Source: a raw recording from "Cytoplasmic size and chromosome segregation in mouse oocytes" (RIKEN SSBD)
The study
Oocytes have an unusually large cytoplasm and their chromosome segregation is error prone. The authors halve or double the cytoplasm of mouse oocytes, film controls alongside, and test whether cytoplasmic size affects the spindle and chromosomes in meiosis I.

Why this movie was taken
It is one of many live recordings made to compare oocytes of different cytoplasmic size. Whether this oocyte is halved, doubled or control was not recorded, nor was the stage at the first frame. Left panel: confocal fluorescence, maximum projection of 11 planes 4 µm apart. Green (EGFP channel) is probably spindle microtubules and magenta (mCherry channel) probably chromosomes; both are inferred, as the archive names no markers. Right panel: transmitted light, middle plane only. Field 53 µm, 0.119 µm per pixel, so the whole oocyte may not be in view. 200 frames, about 4.87 min apart, 0 to 968.7 min; 23 are missing and black. Jumps of the whole field are probably microscope re-centring. Images are smoothed, gamma 0.8, with fixed contrast per channel; bleaching is uncorrected. The recording was not chosen for its content and may be uneventful.

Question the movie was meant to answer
How do the green and magenta signals change in form, arrangement and position over time in this oocyte, and does it divide during the recording?

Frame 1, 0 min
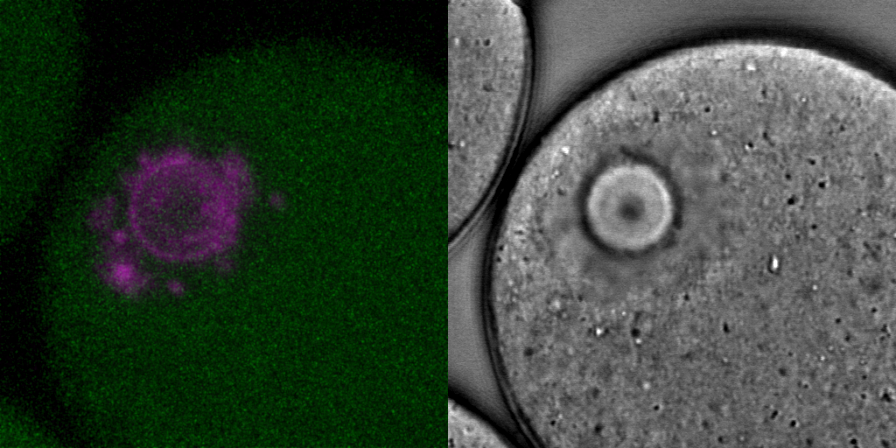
This is a mouse oocyte, most likely still in prophase I arrest, with its genome held in a large nucleus, the germinal vesicle. The probable chromosome marker forms a shell around a round nucleolus about 10 µm across, with further clumps scattered outward. Such chromatin wrapping is known from fully grown, transcriptionally quiet oocytes that are competent to mature. In transmitted light the nucleolus sits in a smooth, granule-poor zone, probably the nucleoplasm, lying off-centre near the cortex. No sharp nuclear envelope is resolved, so imminent breakdown cannot be excluded, but the intact nucleolus argues that it has not long passed.

The probable microtubule marker is diffuse through the cytoplasm, with no spindle or obvious asters, as expected if most of it is unpolymerised.

In mouse oocytes generally, Cdk1 activation dissolves the envelope, chromosomes condense, and microtubules assemble a spindle without centrioles. The spindle becomes bipolar, aligns the paired homologues and moves to the cortex, where anaphase I expels half of them in a small polar body. A larger cytoplasm supplies more spindle material but dilutes nuclear factors and checkpoint signals; the study asks how this affects spindle and chromosome behaviour. This oocyte's size treatment is unknown, and the cell extends beyond the field.

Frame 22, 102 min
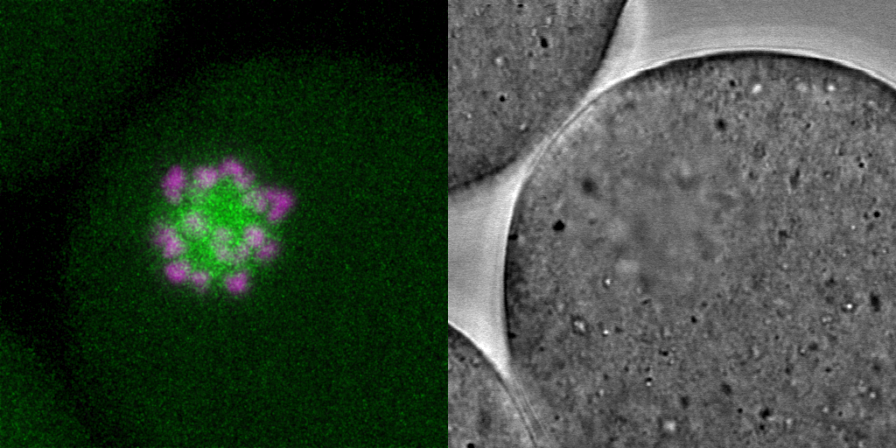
The oocyte has left prophase arrest and entered prometaphase I. The nucleolus still stands at 15 min but is gone at 24 min, when the chromatin has gathered into bright clumps, so the germinal vesicle probably broke down in between. Cdk1 activity is the likely driver, condensing chromosomes and dismantling the nucleolus and envelope.

Microtubules first become clear among the chromosomes at 39 min and build up strongly there by 54 min, while the surrounding cytoplasm stays diffuse. This supports both marker identities and fits the acentriolar assembly known in these oocytes, in which chromatin-derived Ran-GTP and microtubule-organising centres promote polymerisation.

The central cluster of chromosomes loosens by 68 min, and by 102 min distinct bodies, probably bivalents, lie mostly around the rim of a microtubule mass, the whole about 16 µm across. In other mouse oocytes, chromosomes likewise move outward onto the microtubule ball's surface before biorienting. No bipolar axis is clear, though a spindle viewed end-on could look similar. The assembly remains off-centre, and the oocyte has not divided.

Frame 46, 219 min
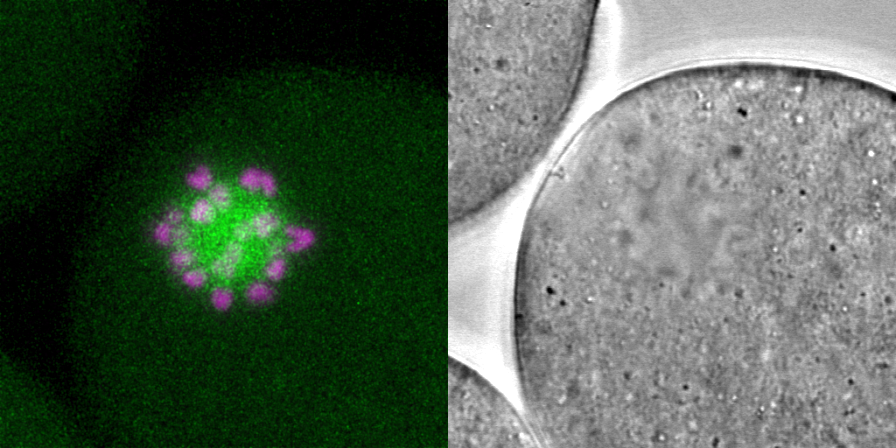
The oocyte stays in prometaphase I, with its chromosomes held at the surface of the microtubule mass rather than gathered into a plate seen edge-on. They still form an open ring, with several lying across its middle, and the array widens only slightly. Individual bodies shift, but a bent, probably V-shaped bivalent keeps projecting from the same side from 122 min onward, so the assembly does not appear to tumble much.

This slow rearrangement fits known mouse oocyte behaviour: kinetochore attachments mature over hours while motors such as kinesin-5 sort microtubules into two poles, and chromosomes form a ring-like "prometaphase belt" around the lengthening spindle (PMC12457643). A belt viewed down its axis would look like this, as would a still apolar ball. The bodies over the centre are hard to place in depth by projection.

The spindle stays off-centre with no clear approach to the cortex, and there is no segregation or polar body. About 195 min after probable envelope breakdown, that is not obviously a delay: cultured mouse oocytes take 3.4 ± 1.3 h to stabilise a bipolar spindle (PMC7253481).

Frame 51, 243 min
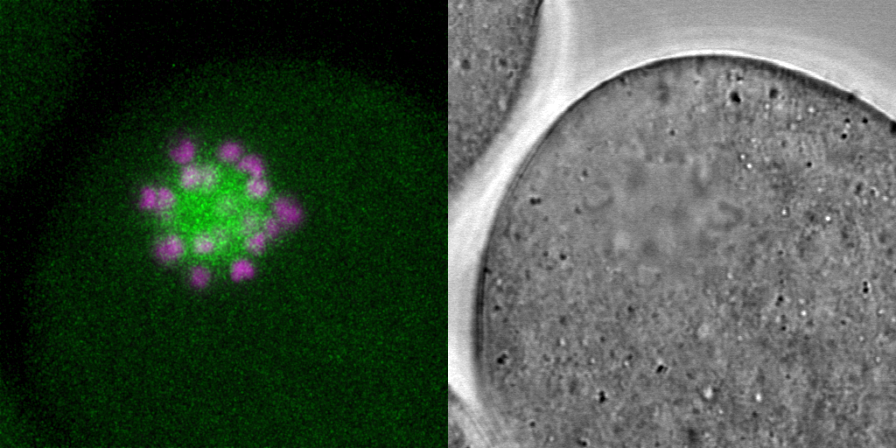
The oocyte remains in prometaphase I, and its bivalents are perhaps becoming more completely arranged around the microtubule mass. Bodies still overlay the centre up to 234 min, but by 239 and 243 min the middle is largely microtubule signal and most chromosomes lie on or near the rim. The trend is modest, and planes 4 µm apart can dim a chromosome lying between them, so it needs to persist.

In transmitted light at 243 min, curved bodies in the granule-poor spindle zone match chromosomes on opposite sides of the ring. Those bivalents therefore share roughly the same depth, as expected for a prometaphase belt seen down the spindle axis, although the equator of an apolar ball would look similar. If it is a belt, kinetochore capture and chromokinesin forces are probably drawing bivalents toward the spindle equator.

The ring stays about 19 µm across and roughly as far from the nearest cortex as before. The oocyte shifts relative to its neighbour, but there is no clear spindle migration, segregation or polar body.

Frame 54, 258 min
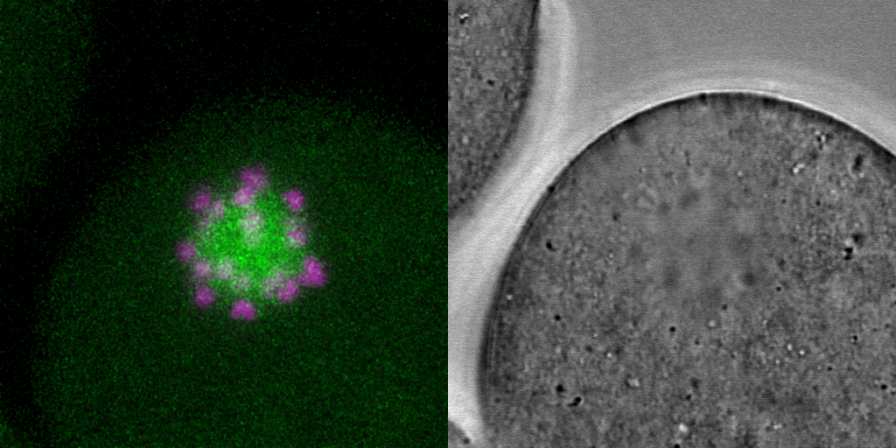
The bivalents stay held in one connected array, and the main change is that the array turns. From 243 to 258 min the rim chromosomes keep nearly the same order while the ring turns about 25–30° clockwise, with about half of the turn between 248 and 253 min; the prominent body on the side away from the nearest cortex swings with them. This coherent turn suggests microtubule connections hold the chromosomes together rather than each exchanging place independently. The oocyte also shifts against its neighbour, so rolling of the whole cell is a likely cause; active spindle rotation is possible.

At 253 min transmitted light resolves a V-shaped body matching a rim chromosome, probably a bivalent with its arms splayed. Chromosomes again overlay the inner microtubule mass at 258 min, so the clearer centre noted at 243 min has not persisted and gives little evidence of progress toward a belt. The ring remains about 18 µm across, with no clear approach to the cortex, segregation or polar body: the oocyte is still most likely in prometaphase I.

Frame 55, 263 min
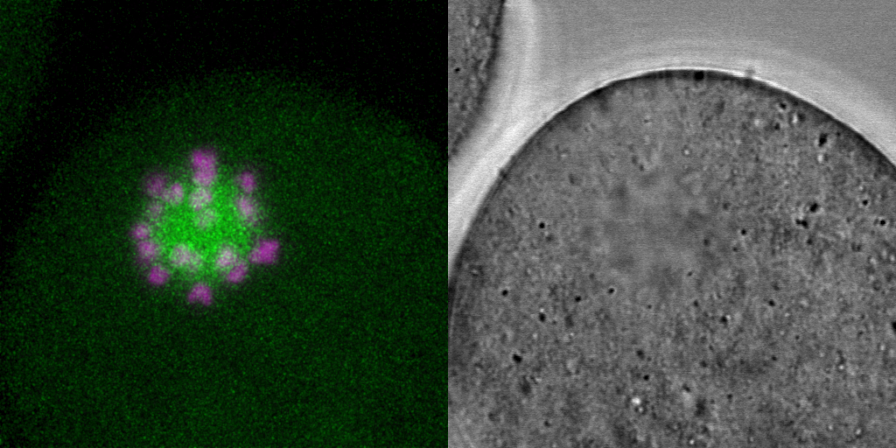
The chromosome–microtubule assembly keeps its organisation, and the oocyte remains most likely in prometaphase I. The rim bivalents hold the same order and spacing, and the prominent one on the side away from the nearest cortex is still in place relative to its neighbours. The coherent turn that ended at 258 min has therefore not continued, which fits a brief roll of the cell better than sustained active spindle rotation.

The array moves about 6 µm across the field, but the nearby cortex moves by almost the same amount, so this is displacement of the whole oocyte or re-centring rather than spindle migration. The neighbouring cell shifts slightly less, so the two oocytes probably also moved a little against each other.

Several bivalents still overlay the inner microtubule mass, and their small shifts, within projection error, show no progress toward a belt or plate. Spindle poles remain unresolved, and there is no segregation or polar body.

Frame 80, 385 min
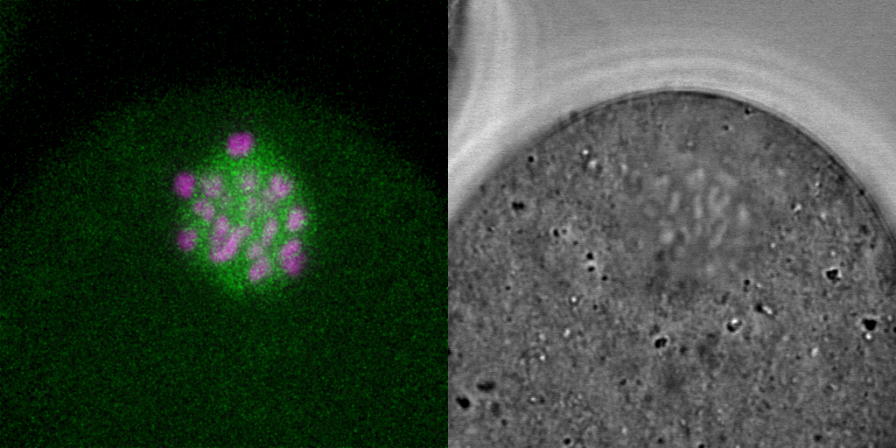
The microtubule mass now shows clear bipolar organisation, and the oocyte is in late prometaphase I, perhaps nearing metaphase. After changing little to 282 min, the mass widens by 302 min, and by 321 min is a blunt-ended spindle about 23 µm long and 14 µm wide. Kinesin-5 probably drives this by sliding antiparallel microtubules apart, although tilting of an already bipolar spindle into side view could contribute.

By 346 min most bivalents form an oblique band across the spindle's middle, probably through chromokinesin forces and maturing kinetochore attachments, but at least one lies outside it. The axis then differs from that at 321 min, and by 365–385 min the spindle looks round again, probably viewed near end-on rather than collapsed. Transmitted light supports this, showing many elongated bodies at one depth, as expected for a plate seen face-on. Spindle turning or cell rolling could explain the reorientation. Outlying bivalents remain, and there is no clear cortical migration, anaphase or polar body.

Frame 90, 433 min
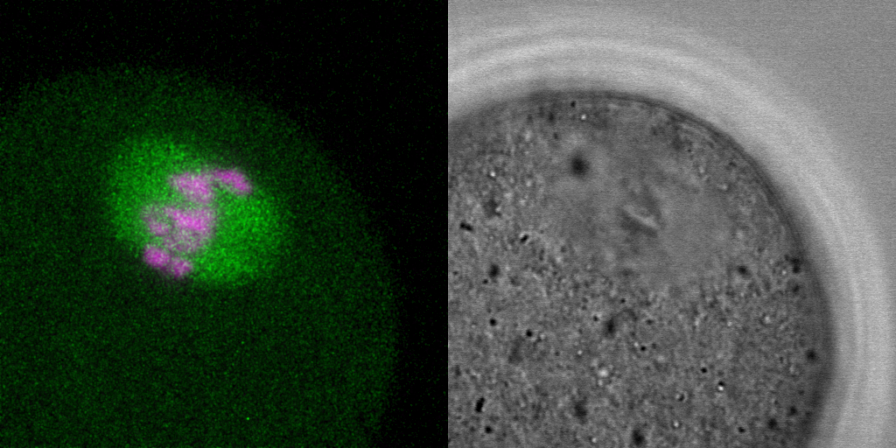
The oocyte has probably reached early metaphase I, with its bivalents gathered near the spindle equator. As the spindle turns back toward side view between 399 and 419 min, the bivalents resolve into a ragged band about 13 µm long across a microtubule array roughly 24 µm long. This supports the earlier end-on reading of the 385 min spindle over a collapse.

The outlying bivalent still visible at 409 min is no longer distinct from 419 min, so it probably congressed, although overlap in projection could hide it. In transmitted light from 419 min, elongated bodies near the equator lie roughly along the spindle axis. That is expected if homologous kinetochores are attached to opposite poles and pulled apart while chiasmata hold them together.

Granule positions also change greatly, so cell rolling may account for much of the turn. The spindle now lies roughly parallel to the nearest cortex, with the band still about 15 µm from it, so migration is not evident. There is no anaphase or polar body.

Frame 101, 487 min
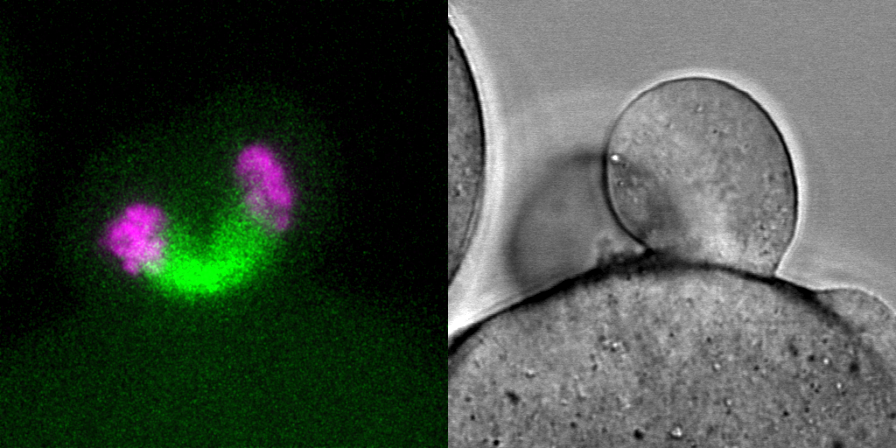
The oocyte has entered anaphase I, probably after APC/C activation lets separase cleave arm cohesin and release the chiasmata. The plate persists to 453 min and is still one group at 462 min; by 467 min the spindle is nearly end-on and close against the cortex, its chromosomes having come from about 16 to 10 µm from the surface. Anaphase may already have begun then, with two sets overlapping in depth. By 472 min two chromosome sets sit about 14 µm apart and the nearby cortex already indents between them; by 487 min they are about 16–17 µm apart and more compact. Microtubules concentrate between them in a bent array, as expected of a central spindle whose crosslinked midzone directs the furrow. In mouse meiosis I, spindles not perpendicular to the cortex furrow early in anaphase, and only on the nearer side (PMC6168559), which fits this one-sided ingression.

Unusually, from 477 min the cortex bulges at two places: in transmitted light each set appears to lie in its own protrusion, with the midzone near the cleft between them. In anaphase II mouse oocytes, a spindle lying parallel to the cortex raises paired bulges, one over each set (PMC8448345), and a similar mechanism is likely here. Cytokinesis is not yet complete, and which set will be retained is unclear.

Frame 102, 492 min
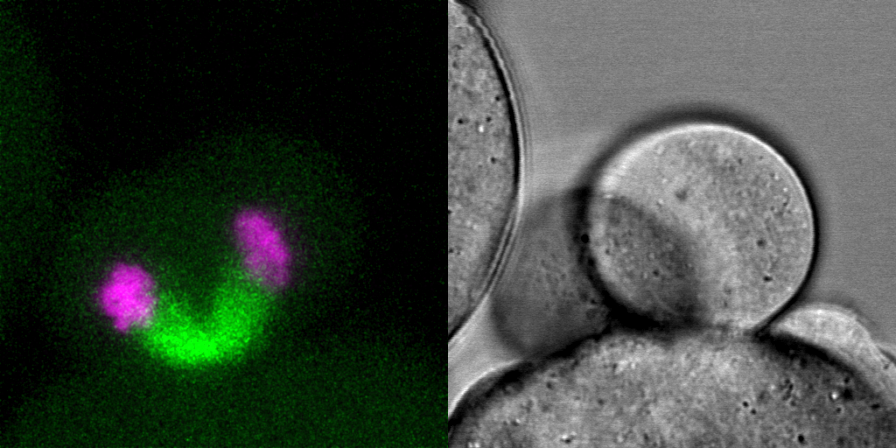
The oocyte remains in anaphase I, with its chromosome sets well apart while its surface keeps deforming. The two sets project about 17 µm apart and are compact, but the bulges holding them lie at different focal depths, so the true separation is larger and this interval cannot show that segregation has finished. Microtubules still join them in a bent array, densest near the cleft; this persisting midzone suggests that the furrow has not yet pinched it into a tight midbody.

Both protrusions appear to enlarge relative to the main cell, and the sharper one widens from about 22 to 27 µm, although a focus change could exaggerate this. A smaller bulge also swells on the main cell beside them. In mouse meiosis I, falling Cdk1 activity triggers actin polymerisation that pushes the anaphase spindle into the cortex and makes it protrude (PMC6168559); a similar push, with pressure from the contracting main cell, probably drives cytoplasm into both bulges. The whole oocyte shifts about 7 µm across the field, so the chromosomes' displacement is not independent migration.

Each set still projects within its own protrusion, leaving no chromosomes visible in the imaged part of the main cell. Unless one bulge later retracts, normal one-sided polar body extrusion would be compromised; cytokinesis is not complete.

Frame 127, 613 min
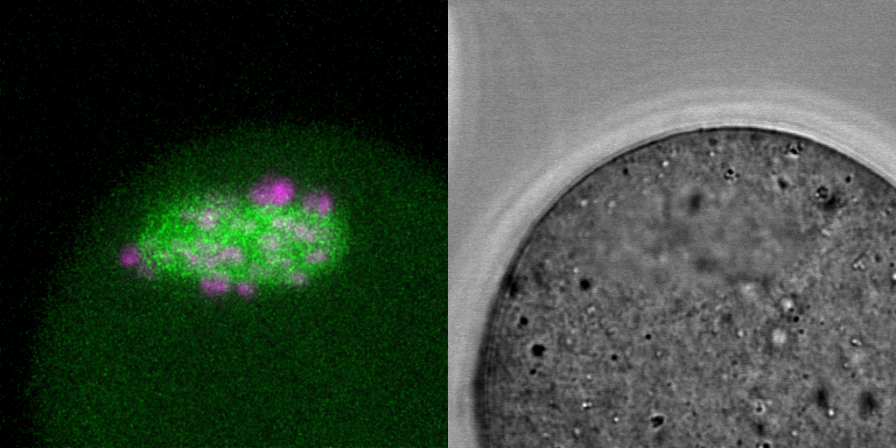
The oocyte has failed cytokinesis, and both products of anaphase I have rejoined in one cytoplasm. The sets moved to about 28–31 µm apart by 501–511 min while the midzone narrowed, and by 555–560 min it was a thin thread through the cleft, so the furrow did ingress. The thread was gone by 565 min, and by 574 min both bulges had retracted into one smooth contour; granular material, probably shed fragments, that had collected in the cleft was left outside. Abscission evidently never sealed the bridge; why is unclear. In anaphase II mouse oocytes the furrow stays an open half-ring until the spindle has rotated one set inward, and only then closes at the base of the polar body (PMC8448345). Here both sets stayed in their bulges, so the ring may never have closed.

The oocyte has probably entered meiosis II, since rising Cdk1 normally follows without an interphase. Each set, loosening by 555 min, had its own microtubule mass by 570–574 min, about 21 µm apart. These touched by 584 min and were continuous by 589 min, probably through motors crosslinking their microtubules, and now form one array about 26 by 12 µm. Chromosomes are scattered over it without a plate. If all are retained, it holds about 40 dyads instead of 20, so polar body extrusion has failed despite segregation.

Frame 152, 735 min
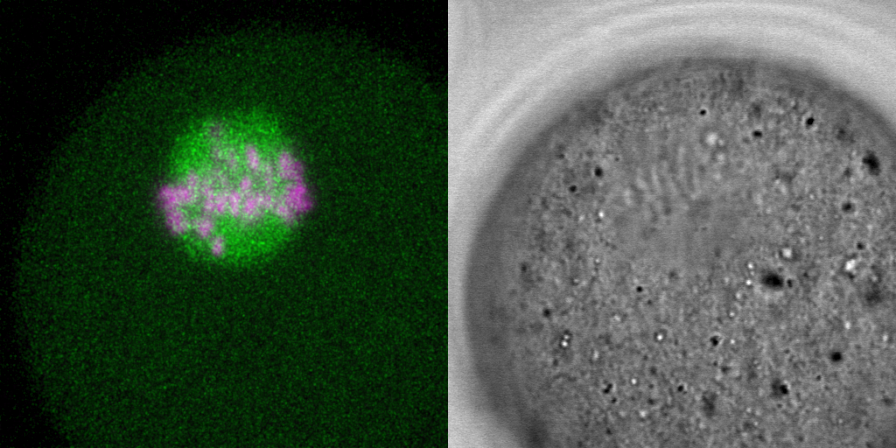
The oocyte has rebuilt its reunited chromosomes into one bipolar spindle, probably reaching a metaphase II-like state without having shed a polar body. Chromosomes scattered over the array at 613 min gather toward its waist by 633–652 min, and by 672 min most form a band about 17 µm long across a spindle roughly 21 µm long and 14–15 µm wide. Motors and crosslinkers have probably focused the merged microtubules into two common poles, while kinetochore attachments and chromokinesins drew the chromosomes to the equator. The spindle is about as wide as in metaphase I, and measured the same way the band is only slightly longer, so neither tells how many chromosomes it holds. Total chromosome signal is more telling: it has not fallen since metaphase I, whereas it halves in another oocyte of this set that sheds a polar body. That supports retention of both anaphase sets, though dyads cannot be counted.

The open, ring-like arrangement at 696 min and partly at 735 min probably reflects a tilted plate, not dispersal; transmitted light shows elongated bodies side by side there. A few chromosomes still appear outside the main band. No anaphase or new furrow is visible, consistent with the cytostatic arrest known in metaphase II, but too brief to establish it.

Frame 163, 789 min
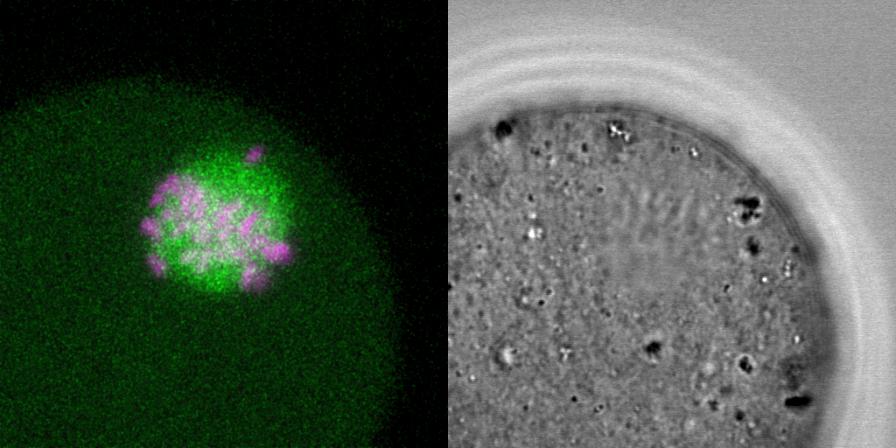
The oocyte keeps its rebuilt spindle in a metaphase II-like state, but one or more chromosomes still fail to join the plate. At 755–759 min the spindle lies side-on, about 20 µm long, with most chromosomes in a band about 17 µm across its equator. This supports the earlier reading of a tilted plate rather than dispersal. The plate slightly overhangs the microtubules, perhaps because chromosomes from both anaphase sets crowd one equator.

A body lies near one pole at 755 min, and at 779–789 min one is again at that end, finally just outside the main microtubule mass. It may be the same chromosome, poorly captured or attached to only one pole, but its track is not continuous.

From 769 min the spindle turns and tilts, making the plate look broad again. It also appears closer to the cortex, but granule positions change too, so cell rolling could explain both. There is no anaphase or furrow, consistent with, though not proof of, cytostatic arrest.

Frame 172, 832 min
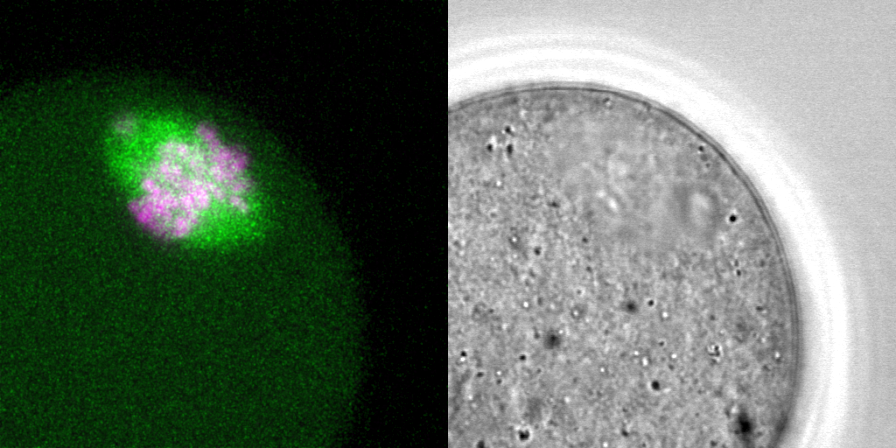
The oocyte holds its rebuilt spindle in a metaphase II-like state, with at least one chromosome still stranded at a pole. The spindle is near side-on at 803–808 min and again by 832 min, when it is about 22 µm long with most chromosomes in a broad, ragged band across its middle. It looks rounder at 798 and 818 min, when the chromosomes spread out, so these changes are most likely tilting rather than loss and recovery of alignment.

A small body marks the same pole in nearly every frame from 793 to 832 min, turning with the spindle; it is faint at 823 and 832 min and merges with the edge of the chromosome group only at 818 min, when the spindle tilts. One persistent chromosome or chromatid is therefore the likeliest reading. It is probably attached only to that pole, or captured too weakly to congress.

The spindle lies roughly parallel to the nearby cortex, as is usual in metaphase II mouse oocytes, but granules rearrange too, so cell rolling could explain its turning. There is no anaphase or furrow, consistent with continued cytostatic arrest.

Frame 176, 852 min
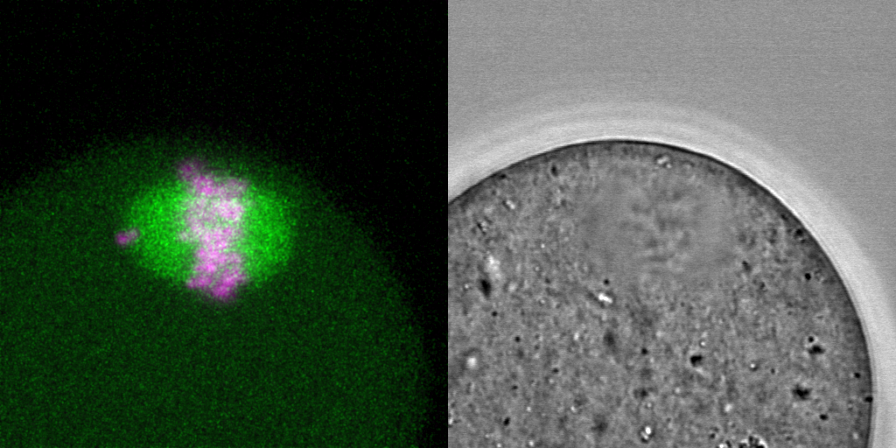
The oocyte keeps its rebuilt spindle in a metaphase II-like state, and a side-on view now separates one stable plate from a chromosome stranded at a pole. The broad, ragged band of 832 min narrows steadily to about 7 µm by 852 min while staying about 17 µm long, across a spindle roughly 20 µm long. Most of the narrowing is probably the plate turning edge-on, though some late congression is possible. Its ends still overhang the microtubules, as expected if both anaphase sets share one equator.

The stray body is visible in every frame of this interval, riding with the same pole as the spindle turns and staying about 10–11 µm from the plate. It now looks elongated, perhaps two-lobed, so it could be a dyad. This strengthens the case for one persistent chromosome, probably attached to that pole alone or held too weakly to congress.

The spindle stays roughly parallel to the nearby cortex as it turns, and granules rearrange, favouring cell rolling. There is no anaphase or furrow.

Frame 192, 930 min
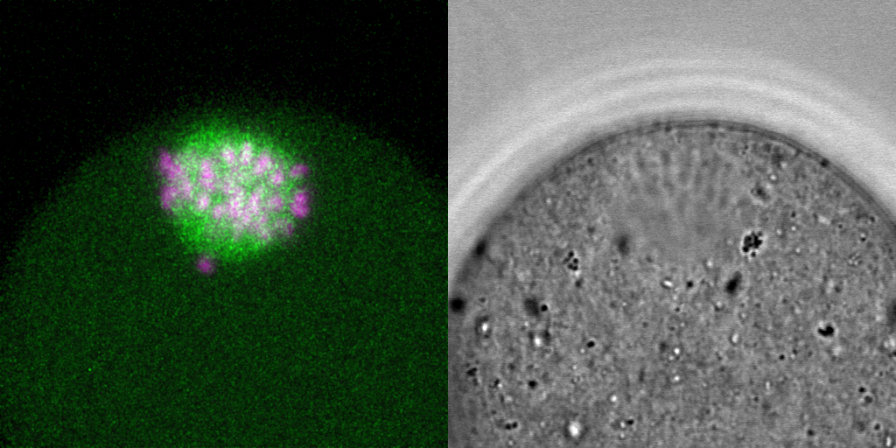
The oocyte keeps its rebuilt spindle in a metaphase II-like state, and most chromosomes are aligned in one compact plate. Seen edge-on at 866–876 min, the plate is only about 5 µm thick and 16 µm long, across a spindle roughly 21 µm long, so much of its earlier raggedness came from tilt. From 891 min the same plate turns broad side toward view, and by 930 min more than 20 chromosome bodies appear spread across the microtubules. That fits retention of both anaphase sets, but overlap and splayed sister chromatids prevent a count. Granules rearrange throughout, again favouring cell rolling.

The stranded body stays at or beyond the same pole through most of the interval: it is seen at 876–881 min, varies from faint to distinct at 891–905 min, and is distinct again at 915 and 930 min, so it still has not congressed. It is lost only briefly, as at 910 min when the plate lies nearly face-on. Another body appears in the opposite half-spindle at 866 min, but cannot be followed.

More than four hours after the plate first formed, there is no anaphase or furrow. Cytostatic factor probably maintains this arrest by inhibiting APC/C through Emi2, although checkpoint signalling from the stray chromosome could contribute.

